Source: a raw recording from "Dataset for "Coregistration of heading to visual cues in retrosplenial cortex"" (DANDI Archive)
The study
The authors image calcium activity in posterior dysgranular retrosplenial cortex of awake, head-fixed mice inside a round, air-floated chamber with visual cues on its wall, and ask how this cortex relates the sense of heading to visual landmarks. Across the collection, heading changes by motor, by the mouse's paws or by turning the mouse; local excitatory neurons or incoming axons are imaged.

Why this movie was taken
It is one of many recordings, with the first of two wall-cue sets swapped between recordings. A motor turns wall and floor around male mouse SKKS088 (first rotation block, lit according to the protocol). Excitatory neurons express GCaMP6s (Slc17a7-Cre transgenic; brighter when calcium rises with firing). One two-photon fluorescence panel, 1.63 µm per pixel; 150 frames, 0.4 s apart, 0-59.6 s at the paper's 10 frames/s (the file states about 20). Heading starts at 154 degrees and increases by about 31 degrees every 1.5 s; full turns end at 17.5, 35.0 and 52.5 s. Cue positions were not recorded. Each frame averages 4 raw frames from a central crop of a longer recording; sideways motion is corrected, focus shifts remain, with light smoothing and fixed contrast. The picture may be rotated or mirrored. It was not chosen for its content and may be uneventful.

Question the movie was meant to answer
Does the activity of individual retrosplenial neurons vary with heading relative to the chamber, and is any such relation repeated across turns?

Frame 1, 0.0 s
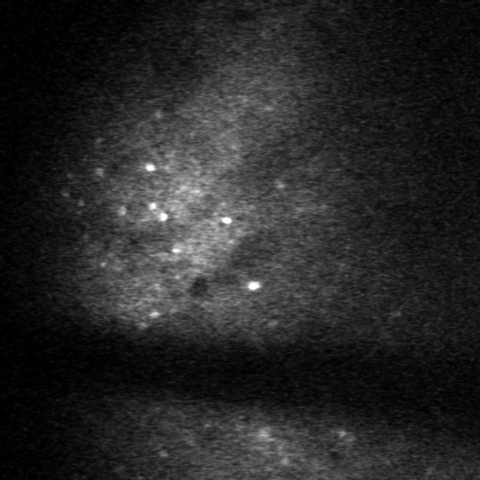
Excitatory neurons of the dysgranular retrosplenial cortex, a region linking visual landmarks to the sense of heading, are being read out through GCaMP6s. Each spike admits calcium through voltage-gated channels; the indicator binds it and brightens, then fades over roughly a second or more, so a burst outlasts the firing itself. In other work, this cortex receives visual input and head-direction signals from the anterior thalamus. Here the motor turns wall and floor around a fixed head, so visual cues and perhaps the moving floor signal a heading change, while the vestibular organs report no rotation. A heading-tuned neuron should brighten at the same heading on successive turns.

At the start, heading 154 degrees, activity looks sparse: about half a dozen compact, soma-sized spots stand out, including a close pair, among fainter cells. Most of the population is lost in diffuse neuropil, the mesh of labelled dendrites and axons. The bright cells may be firing or may simply have high resting fluorescence; one frame cannot tell. The broad dark band separating a second strip of labelled tissue is probably the shadow of a large surface vessel, possibly the midline sinus, and the small dark gap beside the active cells probably a penetrating vessel.

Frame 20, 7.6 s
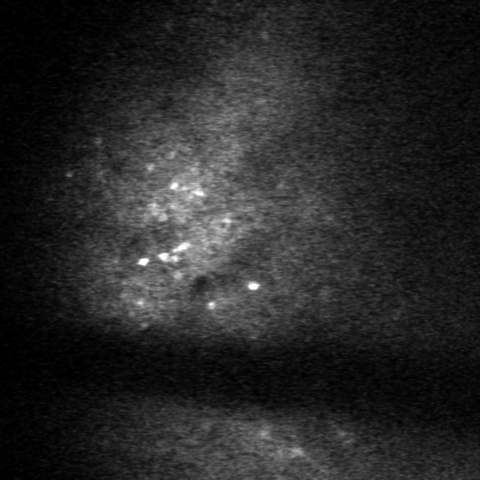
Activity passes from one small set of excitatory neurons to another as heading advances from 154 to about 310 degrees. The bright cell nearest the close pair dims by 2.4 s. The pair fades more gradually and is faint now; a fourth initially bright cell has lost only about half its signal. A neuron in the second strip brightens between about 0.8 and 4.0 s, then subsides. Another above the pair's neighbourhood is up by 0.8 s and stays bright to about 7.2 s, and from 5.2 to 7.6 s a short row of cells below it lights up in succession: its end cell first, then an elongated member, perhaps two touching somata or a soma with its dendrite, then a middle cell. These changes probably reflect firing: the cell beside the vessel gap stays bright throughout, arguing against focus drift as the main cause. That cell probably has high resting fluorescence or fires without regard to heading.

The handover fits neurons preferring different headings, but arousal or spontaneous bursts could also produce it. If heading drives it, the pair should brighten near 17.5 s and the row near 23-25 s.

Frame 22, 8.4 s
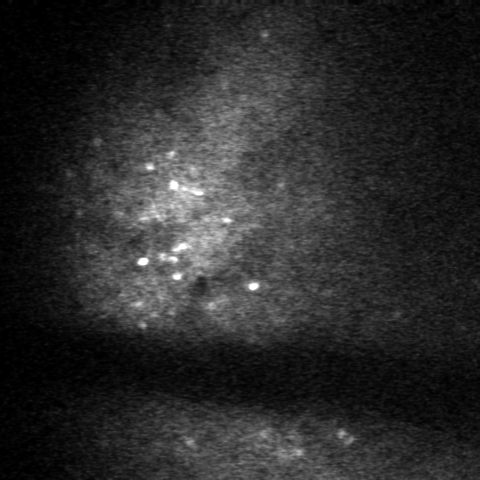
As heading moves from about 310 to 327 degrees, some neurons increase firing while their neighbours fall quiet. Just below the row, a cell beside the vessel gap brightens steadily through 8.4 s, as expected when successive spikes add calcium faster than it is cleared. Meanwhile a middle cell in the row dims, and so does a small cell just past the gap that had come up with the row, so their firing has probably slowed while GCaMP6s releases its calcium. The row's end cell and the long-bright cell across the gap stay saturated, so a modest fall in either would be hidden.

Farther up, one cell reaches its peak at 8.0 s and holds it to 8.4 s; its neighbour, bright since the first second, becomes less compact, with a faint link between them that may be a dendrite or slight focus change. A close couple of cells in the second strip brightens only at 8.4 s.

Opposite changes in close neighbours argue against a global arousal rise or uniform brightness change, but not against spontaneous bursts. If heading drives the cell below the row, it should brighten again near 25.5-26 s.

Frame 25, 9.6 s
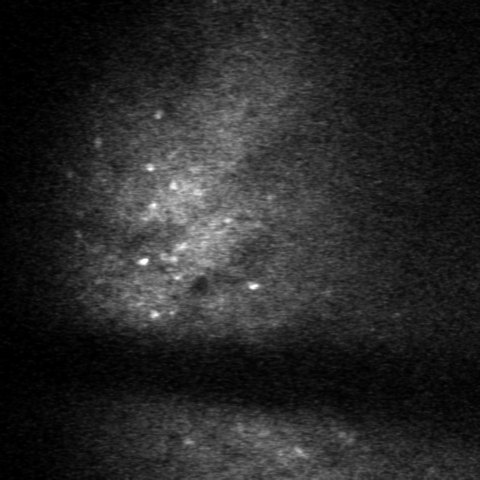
The active set turns over again as heading advances from about 327 to 351 degrees, mostly at a pace that falling calcium could produce. The cell below the row weakens from 8.8 s and has lost about 40% by 9.6 s, the row's elongated member fades slowly, and the close couple in the second strip dims after 8.8 s. Farther up, the two linked cells shrink over the whole interval, and only the last step of one, between 9.2 and 9.6 s, is abrupt; most other cells and the tissue's fine texture also begin to change at 9.6 s, so a small focus shift may be starting. The link, gone by 8.8 s, is weak evidence for a dendrite.

Other neurons brighten against this trend: one far above the row from 8.8 s, and one near the dark band from 9.2 s, stronger at 9.6 s. The latter was also bright from 0 to 4 s, at headings more than 100 degrees away, so a single narrow preference already fits it poorly. If heading contributes, it should return near 26.7-27.1 s. The opening bright cell nearest the pair is back from 8.4 s, also far from its first heading. The row's end cell and the cell across the gap remain bright.

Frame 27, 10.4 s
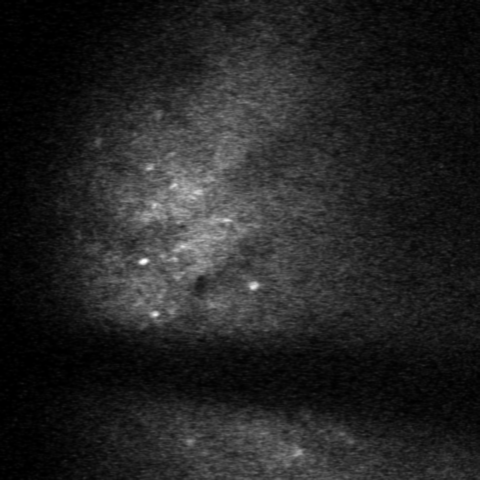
Across this interval the imaged plane probably shifts slightly through the tissue, so most of the dimming can't be read as neurons falling silent. As heading moves from about 351 to 8 degrees, cells in both strips fade together, many within 0.4 s, the neuropil loses about a tenth of its brightness, and the fine texture of the tissue departs from its usual pattern more than at almost any other time. Falling calcium in a few cells may be mixed in, but silence among neurons would not be expected to change the texture of the whole field at once.

Three neurons hold their signal: the row's end cell, the cell near the dark band and the cell across the gap. The last dips at 10.0 s, then returns brighter and rounder at 10.4 s. Renewed firing could do this, but so could a different slice through its soma. The cell near the dark band has now stayed bright for over a second, which is compatible with a burst and slow GCaMP6s decay.

The cell far above the row loses about half its signal, so its earlier brightening is now weaker evidence of firing.

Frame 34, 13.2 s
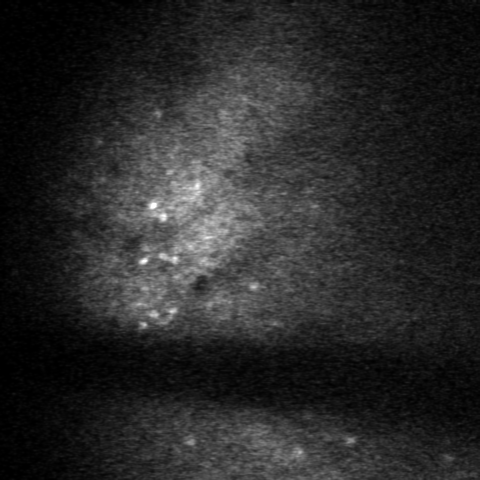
The opening close pair probably fires again as heading advances from about 8 to 66 degrees. Its upper neuron, well above the row, begins to brighten around 11.2 s, is strong by 12.0 s and stays so, as sustained firing loading GCaMP6s would look; its neighbour joins by 12.8-13.2 s. Having been bright first near 154-200 degrees, the pair is hard to reconcile with one narrow preferred heading. Near the dark band, the active cell dims while two cells beside it emerge around 12.0-12.8 s, and one member of the second-strip couple brightens by 13.2 s. The cell across the gap fades from 11.2 s, so it is not as insensitive to circumstances as I first suggested.

The tissue's fine texture stays altered until about 12.8 s and then recovers, so focus adds to these changes, but the staggered order fits a plane shift alone poorly.

Two row cells beside the end cell reappear, from 12.0 s and by 13.2 s, within the same turn as their earlier brightening. They lie where two members of the row lay, so a single preferred heading is less likely for them too. The upper neuron, if heading-driven, should rise again near 28.7-29.5 s.

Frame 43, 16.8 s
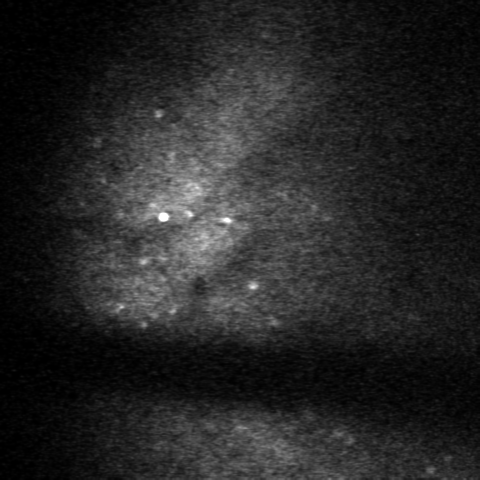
Activity shifts among neurons of the upper cluster and along the dark band as heading advances from about 66 to 140 degrees. The upper neuron weakens by 14.4 s just as its neighbour becomes the brightest cell in view, and the neighbour stays so through 16.8 s. Holding calcium high for over two seconds probably takes repeated firing, although slow GCaMP6s decay helps and display saturation hides its time course. A third cell comes up from 15.2 s, is strongest at 16.0 s and only partly subsides. The fourth opening cell, at the cluster's right edge, returns at 15.6 s and holds, approaching the heading where it was first bright.

Along the dark band, on the far side of the gap, a previously quiet neuron jumps up at 13.6 s, peaks at 14.0 s near 82 degrees and fades over the next few seconds. At the band's other end a cell gives one clear burst peaking at 15.2 s.

The row's end cell recovers briefly at 15.6-16.0 s. The cell across the gap is about twice as bright at 15.6 s as at 13.2 s, so it probably fired again.

Heading tuning predicts the dark-band neuron's return near 31.5 s, the neighbour's from about 31-32 s and the third cell's near 33 s.

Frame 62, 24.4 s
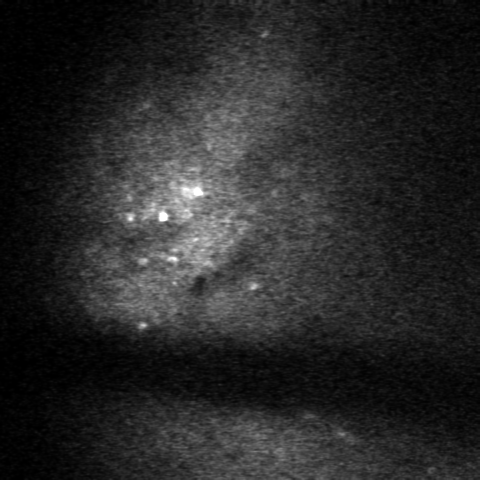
Excitatory neurons continue to trade activity as heading advances from about 140 to 296 degrees, but their repetition across turns is mixed. The upper neuron's neighbour stays saturated throughout, so repeated firing or high resting fluorescence fits better than a narrow heading preference. The cell across the gap brightens at 18.0-19.2 s, then fades by 23.2-24.4 s, at headings where it was bright on the first turn. That argues against stable tuning.

Other neurons come up one by one: one between the cluster and the gap around 20 s, one further above the row from about 20 s, joined by an adjacent cell at 24.4 s, and one beside the persistent neighbour from 23.2 s. The third cell, on its other side, is bright at 21.2-23.2 s, then dims.

Near 18 s the opening pair is only half repeated: the neighbour is bright, as it has been since 13.6 s, but the upper neuron stays weak. The fourth opening cell is bright from 15.6 to about 22 s, spanning its first heading. A row cell brightens at 24.4 s, within the predicted window, but it is the member that came up last on the first turn, about 30 degrees later; the elongated one and the end cell do not return. That is weak evidence for heading tuning.

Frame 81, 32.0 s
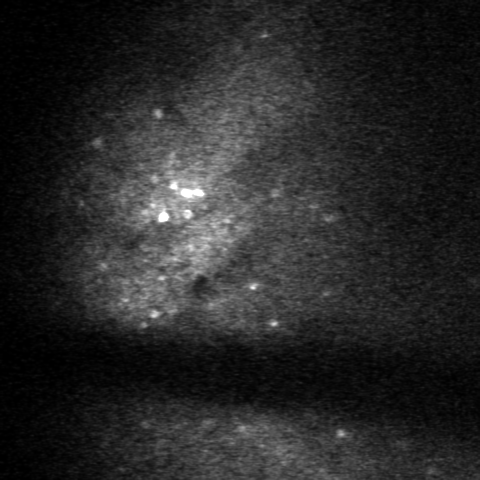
Excitatory firing keeps shifting between neurons as heading advances from about 296 to 92 degrees, and one neuron now gives a clear repeat. The neuron along the dark band on the gap's far side, which peaked at 14.0 s, is silent until 29.2 s, climbs from 30.0 s and peaks at 31.2-31.6 s near 80 degrees, almost exactly a turn later and within its predicted window. A plane shift recurring with the rotation could imitate this, so a third repeat matters.

Nearer the gap's near side, the other dark-band neuron is absent at 25.6 s, bright by 26.8 s and still bright at 31.6 s. Its onset matches the first turn, but it did not repeat its opening activity near 154-240 degrees. One far above the row also appears by 26.8 s, near its first-turn heading, but lasts much longer.

Against stable tuning, the cell below the row and the pair's upper neuron do not clearly return when predicted. The cell across the gap vanishes from 25.6 to 28.0 s, then is bright at 28.8-30.0 s, at headings where it was fading before.

High in the cluster, the left of two adjacent cells takes over by 25.6 s, dips at 28.8 s while the right one holds, and both saturate by 32.0 s. The pair's persistent neighbour shrinks until about 31 s and regrows by 32.0 s.

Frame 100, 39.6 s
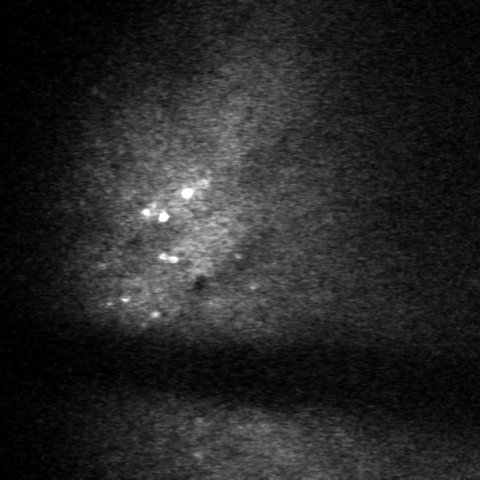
Excitatory firing probably keeps shifting among neighbouring neurons as heading advances from about 92 to 249 degrees. Two adjacent cells between the upper cluster and the vessel gap are quiet at 34.0 s and bright by 36.0 s. Their balance changes: the left leads at 35.2-35.6 s, the right from 36.0 s, and the left catches up by 38.4 s, so they probably fire separately. They are the inner members of the first-turn row, which came up near 310-330 degrees; here they rise near 160-180, against one stable preferred heading.

One upper-cluster neuron fades steadily after 35 s and is lost by about 38 s. A different neighbour peaks at 38.4 s, and another on the opposite flank is strong from 38.4 to 39.6 s. The dark-band neuron that peaked near 80 degrees declines over the next two turns of the active set, roughly as it did on the first turn. The third cell is bright at 32.4-34.8 s, as predicted, though it had also been on at many other headings; the fourth is not.

The cell across the gap is bright around 33 and 35-36 s and faint by 39.6 s, broadly matching the second turn and softening my earlier rejection. Two cluster cells stay saturated, so any tuning in them is largely hidden.

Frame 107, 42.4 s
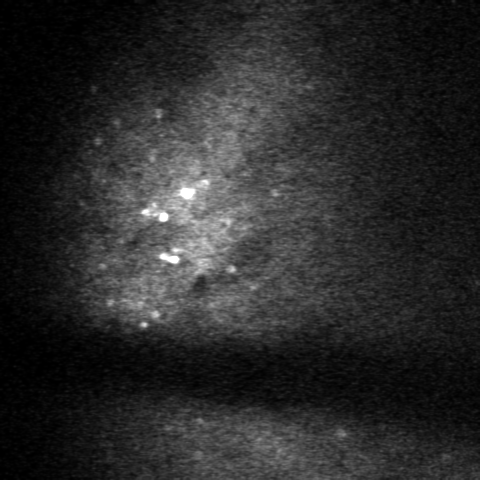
Local excitatory neurons probably reach higher calcium while others decay, as heading advances from about 249 to 306 degrees. The two adjacent cells between the upper cluster and the vessel gap brighten until their somata appear joined, and a fainter third cell emerges beside them from about 40.8 s. Having been bright since 36 s, the pair now spans over 120 degrees of heading, so sustained firing or a broad preference fits better than narrow tuning, although slow GCaMP6s decay and saturation blur its limits.

Nearer the dark band, one neuron fades by 40.8 s, probably as firing slows and calcium clears, while another is clearly brighter by 42.4 s. The upper cluster's flanking cell also strengthens around 42.0 s.

A cell on the gap's far side becomes distinct only at 42.4 s, along with faint cells elsewhere, including the second strip. These could be starting to fire, but the shared timing leaves a small focus shift possible. The persistent cluster cells stay saturated, so they still test nothing about heading.

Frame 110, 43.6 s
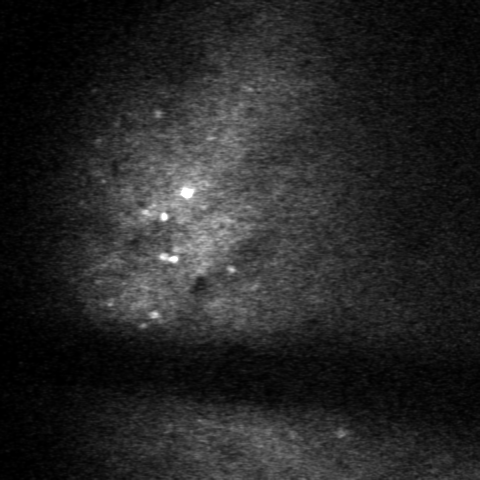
Calcium is probably falling in several excitatory neurons as heading advances from about 306 to 331 degrees. The left member of the adjacent pair weakens slightly from 43.2 s while its partner stays saturated, and a cell left of the upper cluster fades progressively, both compatible with slower firing and GCaMP6s decay. The cluster's flanking cell has been weakening since 42.0 s and loses about half of what remains at 43.6 s, when the neuropil also dims a little. The tissue's fine texture stays as usual, so there is no clear sign of a focus shift, although a small one cannot be excluded.

Near the dark band, one neuron fades while its neighbour holds. The cell on the gap's far side also stays bright, making sustained activity more likely than the momentary focus change I allowed.

Two cells above the cluster emerge at 42.8 s and vanish by 43.6 s, too briefly to separate firing from focus. No cell below the row clearly returns near the predicted 43.4 s, which again argues against stable tuning there.

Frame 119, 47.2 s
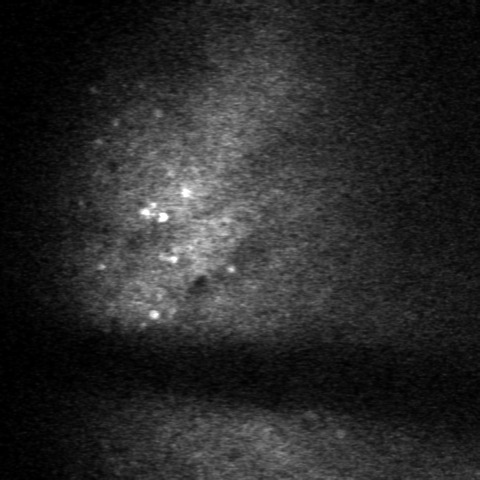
Excitatory firing probably shifts within the upper cluster as heading advances from about 331 to 45 degrees. Its largest cell, long saturated, shrinks and dims steadily until about 46.8 s. This slow decline, while the left-hand cell strengthens, suggests firing has slowed and GCaMP6s is releasing calcium. The left-hand cell is bright by 45.6 s, dips at 46.0 s and is brightest at 47.2 s, when a small cell beside it also emerges; by position this is the upper neuron of the opening pair. The pair's persistent neighbour also shrinks, to its smallest at 46.4-46.8 s, and regrows at 47.2 s. It was similarly reduced before regrowing near 12.8-14 and 31-32 s, so it may carry a heading-related change beneath its saturation.

The adjacent pair below fades by 46.0 s, ending its long active period, and only its right member partly recovers. Several cells dip together at 46.0 s with the neuropil, so a small focus shift may contribute there, though not to the opposite longer trends.

The neuron near the dark band strengthens by 45.6 s, inside the 44.3-47.1 s window matching earlier turns. It was already bright by 42.8 s, however, so support for tuning is modest. If heading governs the fading cluster cell, it should recover around 48-49.5 s.

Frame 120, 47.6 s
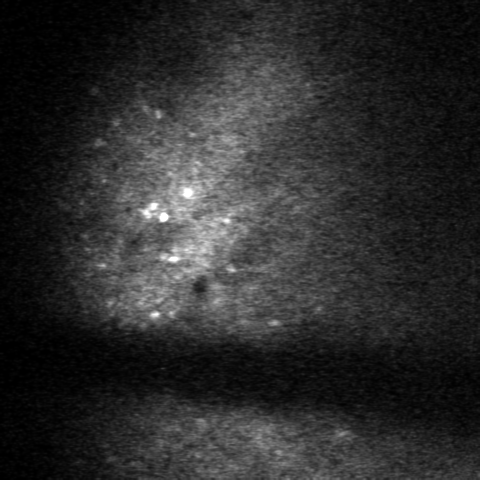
The neuron along the dark band on the gap's far side, active near 80 degrees on both earlier turns, probably starts to fire again as heading advances from about 45 to 53 degrees. It goes from background to clearly bright within 0.4 s, at nearly the heading where it began to climb a turn ago. That is the third onset in the same part of the turn, although it still needs to persist.

The small cell that emerged in the upper cluster at 47.2 s strengthens again while its left-hand neighbour weakens, which continued firing in one and slowing in the other could do. The persistent cluster cells look fuller and rounder, and the neuropil brightens by about 6%. The neuron near the dark band and the cell across the gap lose only about a fifth, a pace GCaMP6s decay allows. The tissue's fine texture changes no more than between ordinary frames, so an abrupt plane shift is not evident, though a gradual one could run across these seconds. The largest cluster cell's fullness comes just before the recovery predicted from 48 s, so it is weak support for heading tuning. A cell newly visible right of the cluster also needs to persist before it counts as active.

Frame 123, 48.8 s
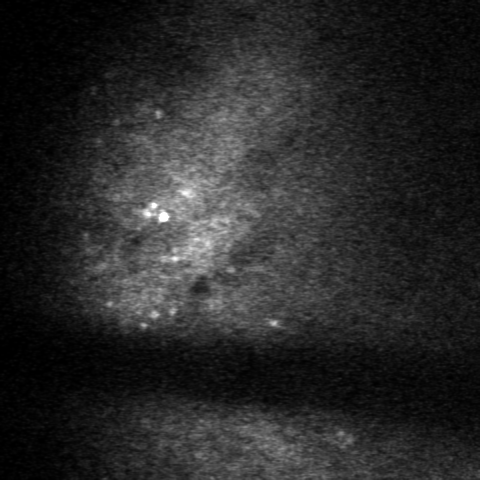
The far-side neuron along the dark band keeps gaining calcium as heading advances from about 53 to 78 degrees, for the third turn running. It persists and strengthens through 48.8 s, at headings where it was rising near 14 and 31 s, so it is now the best candidate for a heading preference in this movie.

Other neurons lose signal. The upper-right persistent cell of the cluster drops from saturation to a faint, flattened spot by 48.0 s and stays dim. That is faster than GCaMP6s usually clears calcium, so its fullness at 47.6 s was probably partly focus, and it shows no recovery in the predicted window so far. The other large cluster cell is saturated and full, so the loss is not uniform. The surviving member of the adjacent pair fades over about 0.8 s, a pace closer to slowing firing.

Nearer the gap's near side, the other dark-band neuron dims from 48.4 s as a small cell beside it emerges. The candidate right of the cluster is gone by 48.0 s and no longer counts. The tissue's texture drifts slowly across these seconds, as it did at similar headings on earlier turns, so a plane shift recurring with the rotation may contribute, even to the repeated cell.

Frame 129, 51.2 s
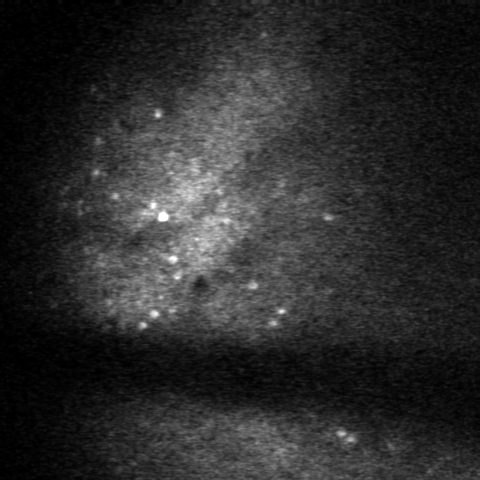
Excitatory firing probably moves out of the upper cluster and into scattered neurons as heading advances from about 78 to 127 degrees. The cluster's left-hand cell fades over about two seconds and is nearly lost by 51.2 s, a pace compatible with slowed firing and calcium clearance. The large neighbour stays saturated, while the upper-right cell sinks into neuropil, so its predicted recovery fails.

The adjacent pair's surviving member strengthens from 50.4 s, and a cell beneath it appears by 50.8 s. Near the dark band, one neuron emerges at 50.8 s as its close neighbour dims, which uniform focus loss explains poorly. A close couple in the second strip brightens from 50.0 s; if these are the cells seen at 8.4 s, they now respond over 150 degrees away from that heading, against stable tuning.

A cell across the gap appears only at 51.2 s, near headings where that neuron was bright on earlier turns, but its identity and a small focus shift leave this match tentative.

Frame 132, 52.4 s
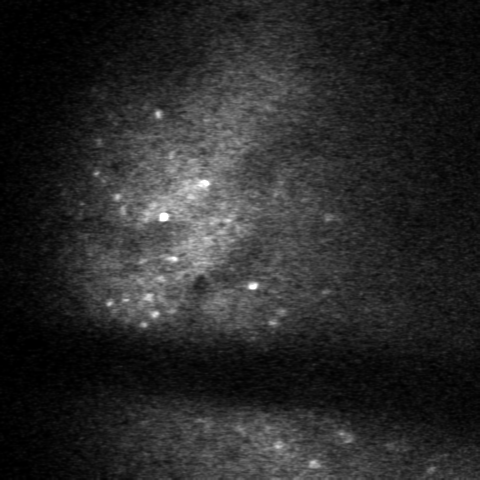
Excitatory firing probably rises in the neuron across the vessel gap as heading advances from about 127 to 152 degrees. Its soma jumps in brightness by 51.6 s and stays bright through 52.4 s, so last note's tentative signal was a real onset. By position it is the original cell across the gap, which has been bright somewhere between about 115 and 190 degrees on every turn. On the second turn, however, it had been stronger near 30-55 degrees, and early in the first turn it was bright almost everywhere, so any preference is broad and unreliable.

A neuron to the upper right of the cluster emerges at 52.0 s and strengthens at 52.4 s, while a small cell beside the saturated persistent one is lost. The adjacent pair's surviving member weakens, and its partner does not rejoin it.

In the second strip, the close couple fades as two other cells appear at 52.0 s. One lies where the strip's bright opening cell lay. It began near 170 degrees then and near 145 now, but was silent on the two turns between, so heading alone did not drive it. Cells near the dark band trade brightness too.

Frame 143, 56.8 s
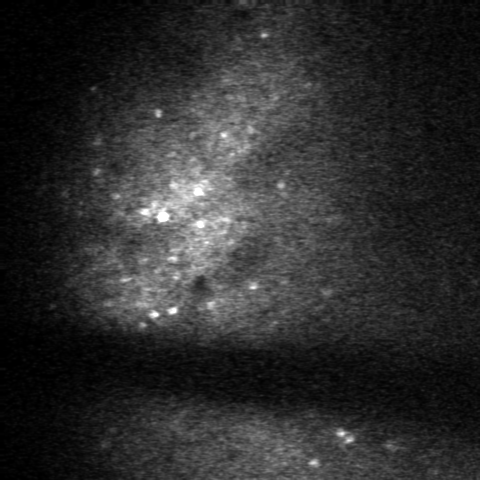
Excitatory firing probably subsides in one set of neurons before a broader, more synchronous group becomes active, as heading advances from about 152 to 242 degrees. The cell across the vessel gap fades gradually after 53.2 s, as expected when firing slows and GCaMP6s releases calcium. Its decline resembles the second and third turns, supporting a broad preference, though the first turn still fits poorly. The second-strip cell that came on at 52.0 s keeps gaining to about 54.4 s and stays bright, repeating its opening headings after two silent turns. The neuron to the upper right of the cluster fades by 55.2 s, while small cells left of the saturated one emerge from 53.2-54.0 s and persist.

By 56.8 s, several cells in and above the cluster, one near the dark band and the second-strip couple are bright together, and neuropil around the cluster is about 13% brighter than at 56.0 s. The tissue's fine texture hardly changes, so a shared burst, perhaps with arousal, fits better than a focus shift, which remains possible. The couple's third heading further weakens its tuning. The adjacent pair does not clearly return at its third-turn headings, so its earlier sustained activity is poor evidence for a broad preference.

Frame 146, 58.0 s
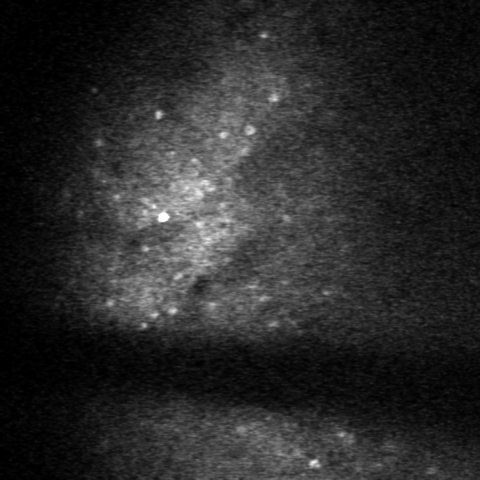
The synchronous group breaks up as heading advances from about 242 to 267 degrees, probably through a mixture of falling calcium and a changing slice through the tissue. In the upper cluster, the left-hand cell loses about four fifths of its signal by 57.2 s, faster than GCaMP6s usually clears calcium, so focus or local tissue movement probably contributes there. The upper-right cell loses less, against neuropil that is still bright, and the tissue's fine texture is unchanged at 57.2 s, so last note's shared burst is not undone. A broader fall comes at 58.0 s, when about a fifth of the cells and the neuropil dim together and the texture departs slightly from its usual pattern. The cell below them, the second-strip couple and the neurons near the dark band fade more gradually, as slowing firing would allow. The large cluster cell stays saturated and uninformative.

Two neurons farther above the cluster brighten at 57.2 s and persist. One shows a ring, probably cytoplasmic GCaMP6s around a nucleus that excludes it, meaning the plane cuts through mid-soma. A focus shift could therefore have revealed it, although new firing remains possible. The mixture makes this interval a poor test of heading tuning.

